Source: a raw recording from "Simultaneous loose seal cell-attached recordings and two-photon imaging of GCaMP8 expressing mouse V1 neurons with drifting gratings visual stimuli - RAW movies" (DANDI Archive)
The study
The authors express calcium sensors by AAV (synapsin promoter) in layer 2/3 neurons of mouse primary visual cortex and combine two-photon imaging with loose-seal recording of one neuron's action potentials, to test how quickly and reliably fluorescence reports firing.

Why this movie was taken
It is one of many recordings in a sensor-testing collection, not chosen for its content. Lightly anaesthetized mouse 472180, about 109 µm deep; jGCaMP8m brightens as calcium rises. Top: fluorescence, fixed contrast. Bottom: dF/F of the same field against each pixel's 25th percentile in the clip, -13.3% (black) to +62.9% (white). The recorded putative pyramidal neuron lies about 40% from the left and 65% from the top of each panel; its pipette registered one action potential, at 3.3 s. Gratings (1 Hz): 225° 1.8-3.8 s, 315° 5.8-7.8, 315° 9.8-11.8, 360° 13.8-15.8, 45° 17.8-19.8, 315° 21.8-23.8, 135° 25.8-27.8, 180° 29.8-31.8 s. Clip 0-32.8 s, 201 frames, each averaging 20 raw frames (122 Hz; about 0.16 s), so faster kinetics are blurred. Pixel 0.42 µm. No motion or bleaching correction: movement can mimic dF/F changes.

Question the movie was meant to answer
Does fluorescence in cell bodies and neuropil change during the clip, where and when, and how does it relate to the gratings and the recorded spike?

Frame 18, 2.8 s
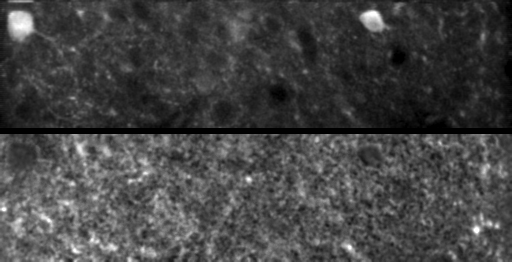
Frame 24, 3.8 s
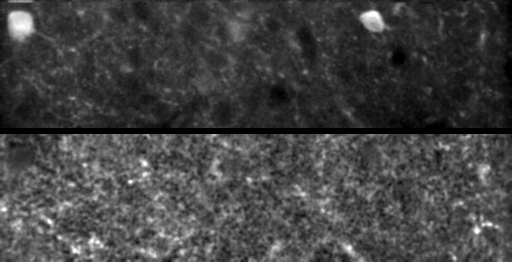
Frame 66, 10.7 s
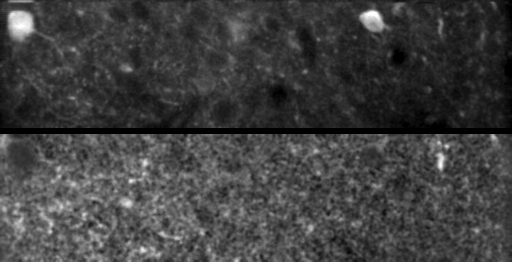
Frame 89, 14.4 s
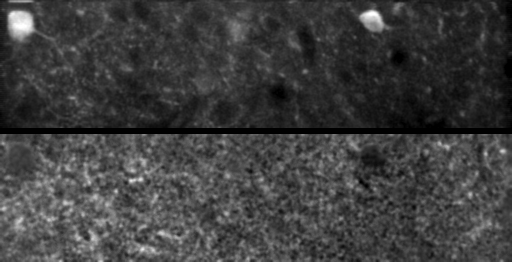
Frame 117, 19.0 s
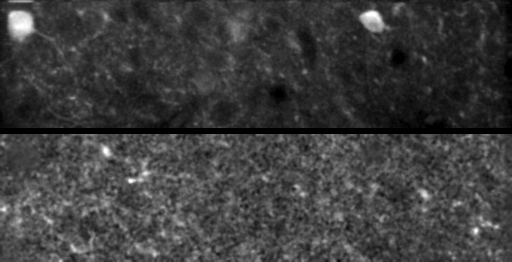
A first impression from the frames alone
The beaded segment follows gratings but drops out of the post-offset rebound. Seen: the segment is lit at 3.8 and 19.7 s near the end of gratings, but it is not distinguishable at 4.6 or 20.5 s, when the neuropil has rebounded after offset; at 20.3-20.5 s the notes put the rebound at about 9%, as high as during that grating. Inference: the rebound is not simply the same fibres firing again. A different population, perhaps recurrent or feedback axons or synaptically driven dendrites, may carry it, while this segment reports stimulus-locked drive. This weakens the notes' reading that the segment merely shares the population signal.

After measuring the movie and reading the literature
Stimulus-driven fibre does not amplify the after-grating bump
One small beaded fibre in mouse visual cortex brightens about three times more than its surroundings while gratings move, but in the four of eight trials where the surrounding tissue lights up again after the grating, the fibre does not re-brighten beyond that background; many other grating-driven spots behave alike, so it is not unusual.

Two tests cannot be run here: full-rate traces, and any identification of the fibre or of the rebound's source. A third, whether the pattern holds generally, came out mixed: one of four testable movies is against it.

The beaded segment right of the left bright soma is a reliable responder. In 8 of 8 gratings it rises to 31-47% while the tissue around it rises to 11-15%.

After offset the surround falls, and in 4 of 8 trials it rises again by about 10 points. The segment changes by -9 to +3 points then. Comparing trials with and without a rebound removes ordinary decay: the segment's excess over its surround differs by -1.1 points (interval -6.2 to +3.8), whereas scaling as in gratings predicts +10. The result holds for three choices of surround. Trials were grouped after looking, four against four.

So the core observation holds for this one segment, but 'drops out' is too strong. It still stands at 20-26%, above its surround, at the frames named; it looks lost because it fades while the background brightens. It also falls less in rebound trials than in others, by slightly more than the surround alone would give at fixed lags. A small own response is therefore possible.

The segment is not special. On held-out trials 85 hot spots have a median excess of 6.0 in gratings and -0.25 in the rebound window, and one group describes them better than two. Individually, 56 of 81 scale with the rebound at less than half their grating gain. In other movies the counts are 84/93, 36/67 and 31/82, with 102/107 in a movie of weak responses. Stronger spots also keep more of their own signal (rho 0.52).

Does another population carry the rebound? Possibly in part. A blob near the segment reached 36% and 43% in rebounds 1 and 5 but 15% and 4% in those gratings; two other bodies average higher in the rebound. All are inconsistent across trials. The bump is also not a dependable offset response: p 0.07 in this movie, 0.97 over 46 offsets in six. Spontaneous network events under light anaesthesia fit as well. Feedback or recurrent axons are untested.

Motion and illumination are unlikely: shifts are below 0.35 px, and vessels and bright somata change little. Averaging to 0.16 s blurs decay and firing together but cannot make the trial groups differ.

The source paper does not report this in the passages searched. The nearest paper opened, PMC5519560, shows that V1 neuropil carries a coherent signal much weaker between cells. What is left as new is one neurite and a half-consistent event: a modest example of a known kind.

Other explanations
1. A different set of cells or neurites carries the rebound (the first reader's). FOR: a blob at (126,68) reaches 35.7% and 42.9% in rebounds 1 and 5 against 14.5% and 4.3% in those gratings, which also shows that the method can find a rebound; bodies at (490,47) and (178,22) average higher in the rebound. Rebound maps are modestly repeatable across trial pairs (rho 0.34-0.35). AGAINST: these bodies are inconsistent across trials (blob above its grating level in 4 of 8); main hot spots form one group, BIC 95.7 against 111.9, segment at the 31st-82nd percentile. A partly different mix of active elements: about 0.5. Feedback or recurrent axons in particular: not testable here, about 0.1.

2. The segment fires weakly in the rebound, hidden by decay, saturation or dilution: about 0.3. FOR: points (b) and rho 0.52 above; own decay over roughly 0.5 s. AGAINST: own excess not higher in rebound trials.

3. The rebound is spontaneous synchronous activity rather than an offset response: about 0.5, compatible with the main account. FOR: 4 of 8 trials; no locking over 46 offsets; slope near 1 also in late blanks. AGAINST: peaks in the main movie fall 0.6-0.9 s after offset, p 0.07.

4. Motion, focus or illumination: under 0.05.

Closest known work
Nearest: PMC5519560 (opened in part): grating responses of mouse V1 L2/3 neuropil, lightly anaesthetised and awake. Same: neuropil carries a highly coherent shared signal (patch noise correlation about 0.82 under light anaesthesia), much weaker between cells. Differs: somata and patches, not single neurites; no offset rebound in the parts read. Left as new: one neurite whose grating response does not predict its share of a post-offset neuropil event.

PMC4537103 (opened): delayed reactivation of mouse V1 hundreds of ms after a grating flash. Differs: awake, brief flashes, somata and LFP, nearly all neurons take part.

PMC2441438 (opened in part): OFF responses in superficial visual cortex by dye imaging and spiking. Differs: ferret, luminance squares, no neurites.

PMC8918919 (opened at keywords): LP axons in V1 with gratings; no offset result in the returned passages.

PMC12369306 (abstract only): rebound after optogenetic inhibition in anaesthetised V1; a different trigger.

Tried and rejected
- Random-time null for dip-to-peak: p 0.53, but it includes grating onsets, a poor null. Fixed-lag change instead: p 0.07 in main, 0.16 to 0.99 in the others.
- Gaussian mixture for two groups: one component in main, two in rec_15986828, three in rec_15986836. The last two have no usable rebound or no grating drive.
- Baseline-subtracted own rebound/grating ratio: hot spots against surrounds 0.19/0.48 main, 0.29/0.48 rec_15986825, 0.24/0.28 rec_15986824. The last is almost no difference, against the general claim.
- A check chose hot spots on all trials, which inflates grating gain; a check used held-out trials.
- Tests needed but impossible here: full-rate traces (clip averaged to 0.16 s), labelling of axon or dendrite source, measured contamination coefficient for the neurite.

